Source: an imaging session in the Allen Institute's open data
# A motor cortex neuron that learned to fire harder, and fired at the wrong times too

A mouse was given water for raising the activity of one neuron in its motor cortex. Within ten minutes, even under a tightened rule, that neuron could pull a water spout to the mouth in little more than a second, while 21 other cells recorded with it showed no comparable gain. But the neuron also switched on between trials, in plateaus that could hold up the next trial for more than 15 seconds. During its best run of trials, the mouse lost a fifth of its time to the very cell that earned its water.

Around this neuron, the sampled cells behaved like two shifts of workers. The cells that were busiest at rest fell quiet in the task, and a nearly silent set took over. One resting cell, which fired almost without pause before the task, came back when performance finally collapsed.

## The circuit and the experiment

Layer 2/3 of primary motor cortex combines sensory and frontal input and passes the result to the output neurons of layer 5. Here its upper part, about 125 µm deep, was imaged in a head-fixed male mouse nearly six months old. Excitatory neurons carried the calcium indicator GCaMP6s, whose brightness follows firing with a slow decay. Activity is given as ΔF/F, the fractional rise above baseline, so 1.0 is a doubling. The experimenter picked 22 cells by hand, and their proportions need not hold for the layer as a whole.

One of them, the conditioned neuron, drove a motorised spout. On each trial the spout withdrew and, 0.2 s later, a tone sounded. While the neuron's brightness exceeded a threshold, the spout stepped closer, and the brighter the cell, the faster it came. Bringing it 6 mm, or nine steps, within 10 s let the mouse lick for water. The next trial could not start until the neuron had stayed below threshold for half a second. Other work with this task shows that mice learn within minutes and that the conditioned neuron changes more than the cells around it (Daie and colleagues, 2026, bioRxiv preprint). This mouse's earlier training is not recorded.

This session had an extra ingredient. A pulse of blue light, 1 to 5 s long, followed every trial, whether rewarded or not, and the cells could not be seen while it was on. The light was meant as photostimulation, but the records do not identify the virus the mouse had received, so its intended action is unknown.

The recording covers almost five minutes of rest, about two minutes of light pulses alone, and 82 trials, of which 63 were rewarded. The experimenter raised the threshold in steps over the first 17 trials and then left it fixed.

## Rest and task employ different cells

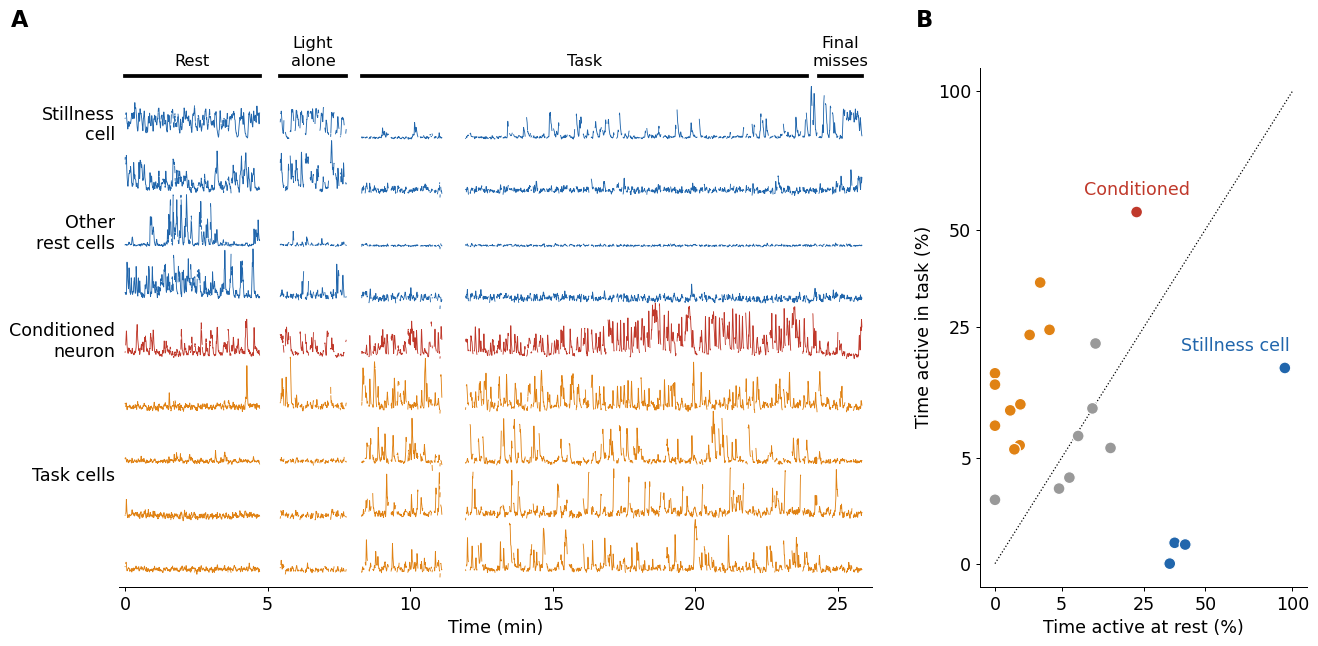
The task hardly changed how much these cells fired in total. Counting a cell as active when it stood more than 0.5 ΔF/F above the shared background, the 21 unconditioned cells were active 13% of the time at rest and 11% in the task. What changed was which cells fired (A shows nine examples, each scaled to its own peak; B shows all 22).

Four cells belonged to rest. The most extreme, here called the stillness cell, was active 95% of the time at rest and 17% in the task, and it was already off in the task's first half minute. The other three fell from 35–41% to 0.2% or less. Ten cells did the opposite. None of them was active for more than about 3% of rest, yet they were active for 6–35% of the task. The conditioned neuron worked both shifts, at 23% and 55%.

A cell's rank in activity was stable between the two halves of rest (correlation 0.88) and between the two halves of the task (0.86). Its rank at rest said nothing reliable about its rank in the task (−0.23). The exchange is not a matter of cells slipping out of focus, since it held when moments with the same focal depth were compared. Light alone left the resting order largely intact (0.85), although two of the rest cells had already quietened during those pulses.

Such two-way switching is known in deeper motor cortex. In layer 5B, movement silences some neurons by damping the slow voltage swings of quiet waking, while a noradrenaline-dependent rise in excitation recruits others (Schiemann and colleagues, 2015, Cell Reports). A similar change of state may operate here, although neither voltage nor arousal was measured.

## Learning enlarged a burst the neuron already had

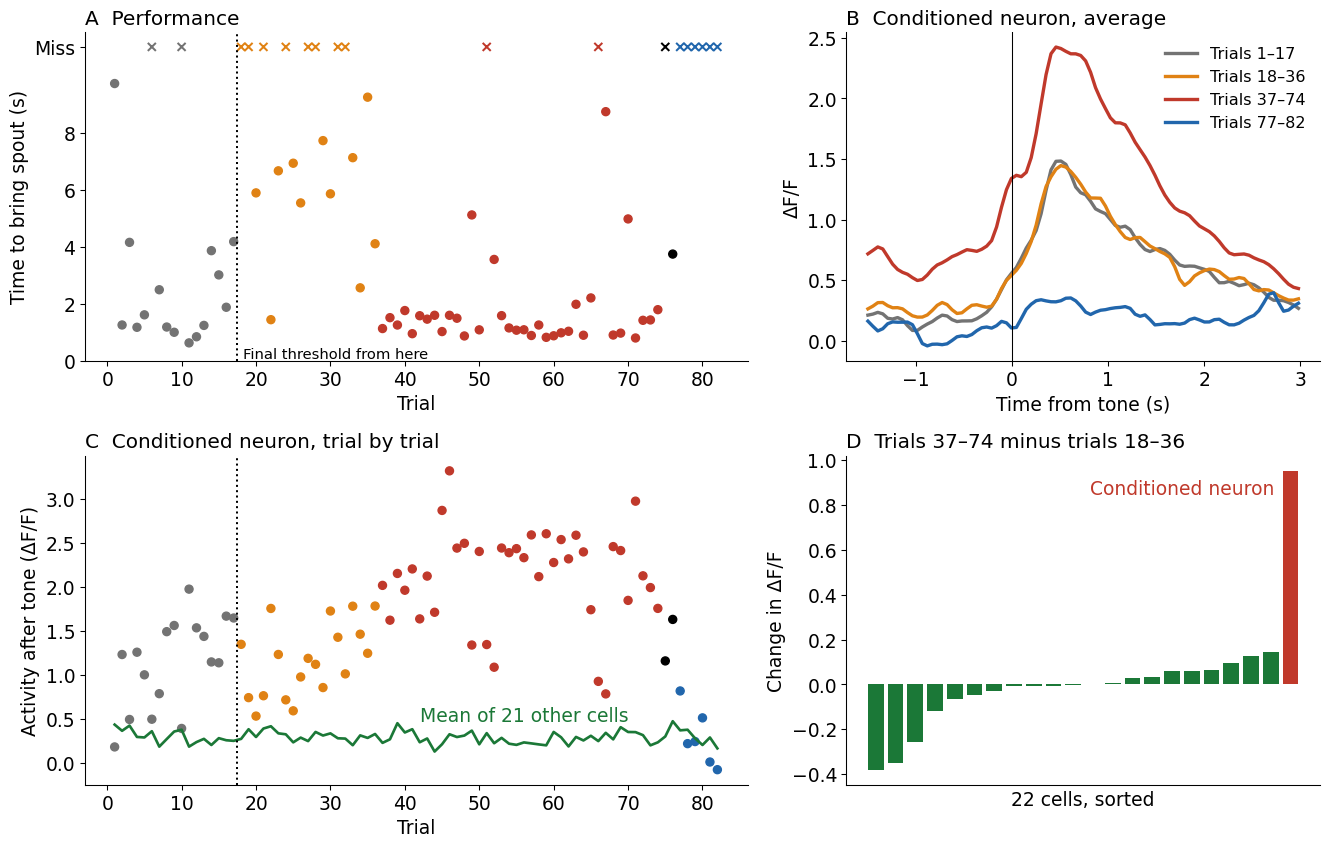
The conditioned neuron answered the start of a trial almost from the outset, with a burst that began as the spout withdrew and peaked about 0.5 s after the tone. Under the early, lenient thresholds this was enough for 15 rewards in 17 trials. Under the final threshold, in trials 18–36, the mouse succeeded only 11 times in 19, taking a median of 5.9 s. Played through the same spout rule, the neuron's resting activity would do as well, succeeding in 58% of attempts. The tissue was brighter at rest, however, and dimmed to match these trials that activity succeeds in only about a third.

At trial 37 performance jumped (A). Of the next 38 trials, 36 were rewarded, 32 of them in under 2.5 s, and the median fell to 1.25 s. Resting activity achieves such speed in about 10% of attempts at best. Rewards rose from 2.4 to 5.3 per minute.

The burst kept its timing and grew in size (B). Averaged over the second that held its peak, it went from 1.17 to 2.12 ΔF/F. Part of the gain was a head start, because activity before the tone also rose, from 0.26 to 0.63, partly as the tail of firing between trials. Although behaviour changed in a step, the neuron's change looked more like a ramp. Its burst first sagged when rewards became scarce, from 1.4 in trials 8–17 to 0.9 in trials 19–25, and then climbed until about trial 46 (C). The step probably arose from the spout rule. Once a single burst was large enough to carry the spout all the way, the mouse no longer had to wait seconds for another.

The gain after the tone was strikingly private (D). The conditioned neuron added 0.95 ΔF/F, the next best cell added 0.15, and the median cell added nothing. No other cell changed reliably, although three drifted down by 0.26–0.38. The head start was less private, since two other cells also gained about 0.3 before the tone. Background fluorescence and focal depth were the same in the two periods, so neither general brightening nor brain motion explains the larger burst.

Daie and colleagues found that learning this task changes local connections, rerouting activity from before the trial toward neurons that drive the conditioned cell. A larger burst fits that account, although their conditioned neurons changed mainly late in the trial and gained little head start. It would also fit a mouse that had refined a movement or posture that drives this cell, and this session cannot separate the two. The mouse evidently did move: its brain shifted by more than 1 µm after about three quarters of tones, both before and after the gain.

## The neuron kept different company in the task

At rest, the conditioned neuron fired together with three other cells, with correlations of 0.35–0.45, and in opposition to the stillness cell (−0.30). One of the three partnerships rested on a single shared bout, but all three appeared again between the light pulses. The neuron and its partners tended to fire when the brain shifted slightly, a sign of body movement, whereas the stillness cell tended to pause. At rest, then, the conditioned neuron looks like one member of a fidgeting ensemble.

In the task, its correlations with the three former partners fell to between −0.14 and 0.03. A cell that had been almost silent at rest became its closest companion, with a correlation that rose from 0.11 to 0.36. This new partner was a separate signal, since the two shared no frame-to-frame noise and could fire apart.

Two of the former partners still responded to the tone, but they followed a different time course. On the 27 slowest or missed trials before the final decline, the conditioned neuron fell from 1.14 ΔF/F just after the tone to 0.38 about three seconds later. One partner held steady at 1.09, and the other climbed from 0.80 to 1.59. These two cells behaved as though the mouse was still trying, after the only cell that mattered had faded.

It is tempting to say that learning cut the conditioned neuron loose from its group. The timing argues against this, because the old correlations were already gone in the first 13 trials, before the main gain. More probably, one movement-related input drives all four cells at rest, and the task brings in other inputs that reach them separately.

## Between trials, the neuron got in its own way

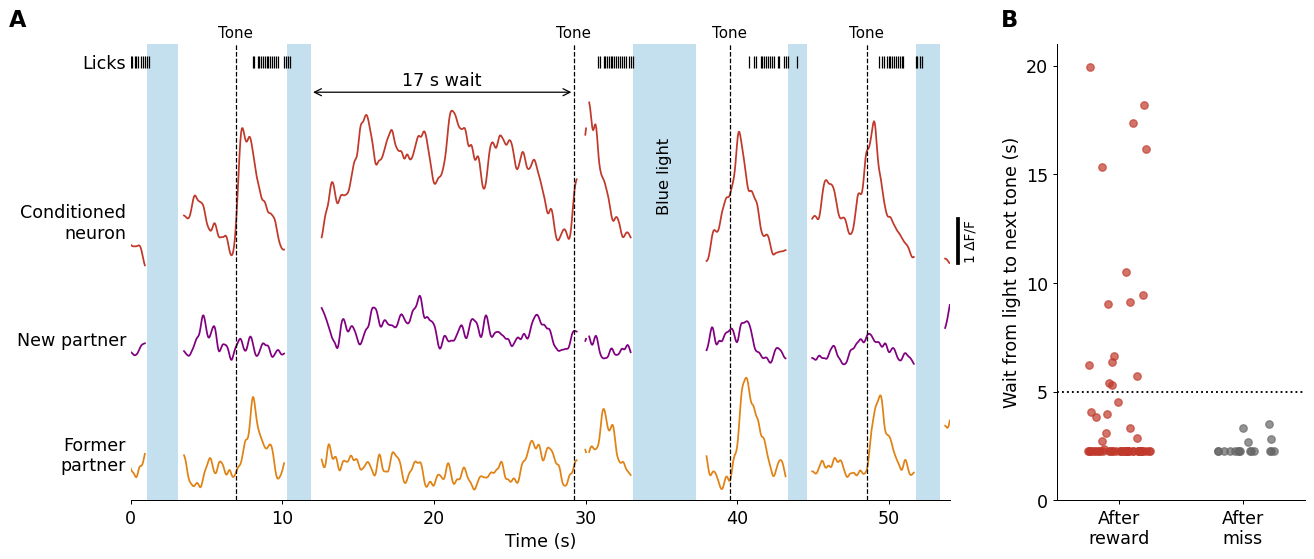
The next tone normally came 2.3 s after the light. On 15 occasions the conditioned neuron stayed so active that the wait stretched beyond 5 s. Five of these waits lasted 15–20 s, although the very longest came on the third trial, when the threshold was low enough for weak activity to hold things up. In trials 37–74, waiting for the neuron to fall quiet consumed 87 of 410 seconds.

These plateaus were not the tail of the rewarded burst. The neuron had dropped to 0.27 ΔF/F during drinking, and it then started afresh during or after the light (A). In trials 37–74 the plateaus averaged 1.8 ΔF/F, close to the 2.1 of the burst that won the water. Yet the two tone-responsive former partners, which reached 1.0 and 0.7 after the tone, stayed at 0.3 and 0.1. The new partner joined some plateaus and sat out others. The mouse never licked the spout during any of them, and its brain lay as still as at rest. Strong firing in this neuron therefore needed neither the tone, nor licking, nor its resting ensemble.

Long waits followed 15 of 62 rewards and none of 18 misses (B). The link to reward is only suggestive, because most misses fell in periods when plateaus were rare anyway, and allowing for this it could be chance (p = 0.11). Longer light pulses did not bring longer waits. Plateaus of about 1.0 ΔF/F already followed the fourth and seventh trials, so this session's learning did not create them. It does seem to have fed them. The neuron's activity just after the light on rewarded trials rose from 0.32 in the first 17 trials to 0.60 in trials 18–36 and 0.87 in trials 37–74.

One guess is that reward strengthened whatever drives this cell without restricting that drive to the trial. Firing after the tone paid off within seconds, whereas firing between trials only postponed the next chance, which is a much weaker lesson. The drive could be an anticipatory posture, recurrent excitation, or the nearness of the spout, which stays at the mouth after a reward. A contribution from the light cannot be excluded.

## The other cells divide up the trial

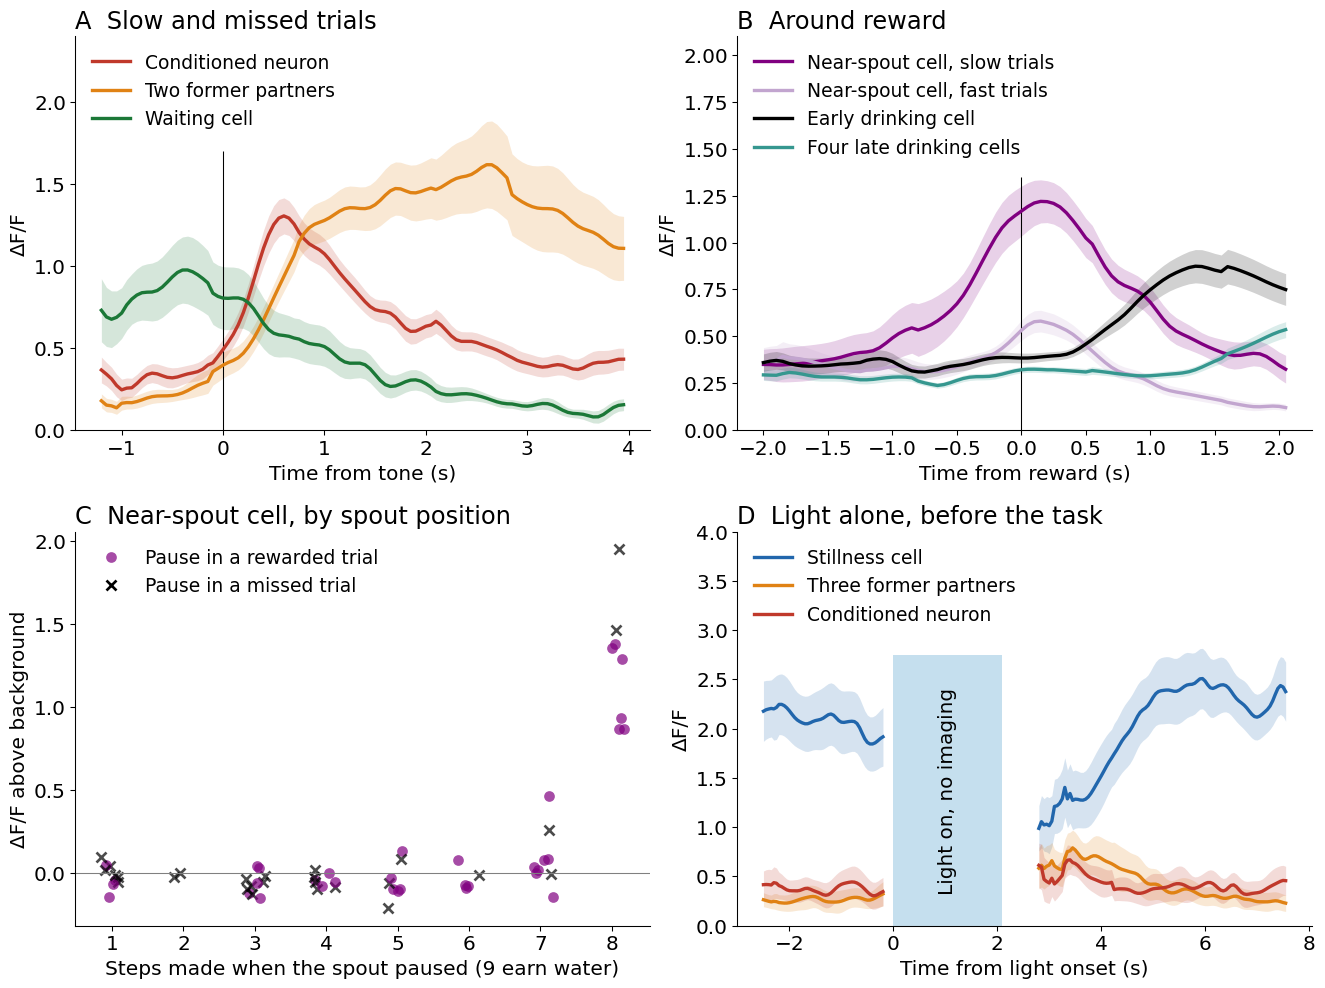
Although only one cell counted, 15 of the 22 changed reliably, by at least 0.2 ΔF/F, across the stages of a rewarded trial. Six peaked in the wait before the tone, which was also the aftermath of the light. Three peaked after the tone: the conditioned neuron and its two former partners (A; shading is the standard error). One peaked as the spout arrived. Another rose about half a second into drinking, and four more rose only after about 1.5 s, although licking, at nearly seven licks per second, had been under way from the start (B). The 21 unconditioned cells identified which of these five stages the mouse was in on 70% of held-out samples, against 20% by chance.

The cell that peaked at arrival was the most unusual, because it needed a nearby spout but no water (C). It fired in all eight pauses that the spout made one step short of the goal, averaging 1.3 ΔF/F above background, and in only one of 54 pauses farther out. On two missed trials the spout stalled at that last step, and the cell stayed on for 5–6 s. At reward it reached about 0.9 on 20 slow successes and 0.3 on 43 fast ones, at least partly because slow approaches lingered longer near the mouth. It then fell quiet during drinking, with the spout still close. A plausible guess is that it fires as the tongue strains for a spout at the edge of its reach.

The drinking cells stayed low at the end of missed trials, so they were not simply anticipating the light. Each responded strongly to only a minority of rewards. Their staggered onsets suggest that they follow successive parts of consumption, such as lapping, swallowing and ending the bout. That assignment is a guess, as only tongue contacts were measured.

## After blue light, the cells looked as if the mouse had stirred

The 13 pulses before the task, each recognisable as a gap of about 2 s in the imaging, show what followed light alone (D in the figure above). The stillness cell dropped from 2.07 to 1.12 ΔF/F, falling on 10 of the 13 pulses, and recovered within about 3 s. The conditioned neuron's three resting partners rose by 0.3–0.8, with much of that coming from a few pulses. The conditioned neuron itself rose by only 0.2, which was not reliable.

With so few pulses, the evidence for any single cell is modest. Cells that fired with spontaneous brain movements at rest tended to rise after light, and the cell that most clearly paused with movements fell. The two patterns correlated at 0.65 across cells, but a handful of cells carry this resemblance, and randomly chosen moments of rest match it at least one time in ten. More telling, 12 of the 13 pulses pushed the cells in this direction, and the brain shifted about twice as far across a pulse as across a similar interval without one.

The simplest explanation is that the mouse noticed the light and stirred. Light delivered to the brain can reach the retina and alter behaviour, though blue does so less than red (Danskin and colleagues, 2015, PLoS One). A direct action on cortex remains possible. Whatever the light did, it did not prevent the conditioned neuron from improving. With no light-free trials for comparison, whether it helped or hindered learning is unknown.

## When performance ended, the stillness cell returned

The mouse missed its last six trials. The conditioned neuron's burst shrank from 2.12 to 0.29 ΔF/F, and on the last two trials it was absent. The cell had not been lost from view, since it reached 2.4 in the closing seconds of the recording, after the task had been stopped. Baseline fluorescence dimmed by about a quarter over the session, but restoring the brightness of the best trials would not have rescued any of the six misses.

Meanwhile the stillness cell went from being active 17% of the time to 70%. Its strong bouts resumed at about trial 75, just before the unbroken run of failures. After 63 rewards, a likely explanation is that the mouse had drunk enough and stopped trying.

Two observations limit this reading. While the mouse was working, the stillness cell's activity before a tone did not predict the size of the coming burst (correlation −0.08), so it was no trial-by-trial gauge of readiness. And the resting pattern did not return in full: two of the four rest cells stayed silent, and a third recovered only partly. The silent pair were the two that had faded under light before the task, so the continuing pulses or the passing of time could explain their absence.

## What this session adds

In this one mouse, entering the task and improving at it acted at very different scales. Starting the task reassigned activity among most of the sampled cells and changed which of them fired together. Practice then enlarged the trial-start burst of just one, over some 20 trials. The change was precise about which cell fired harder after the tone and loose about when else that cell fired. And the enlarged response seemed to depend on the animal's state, for within a few trials of the mouse apparently losing interest, the same tone evoked nothing from the neuron.

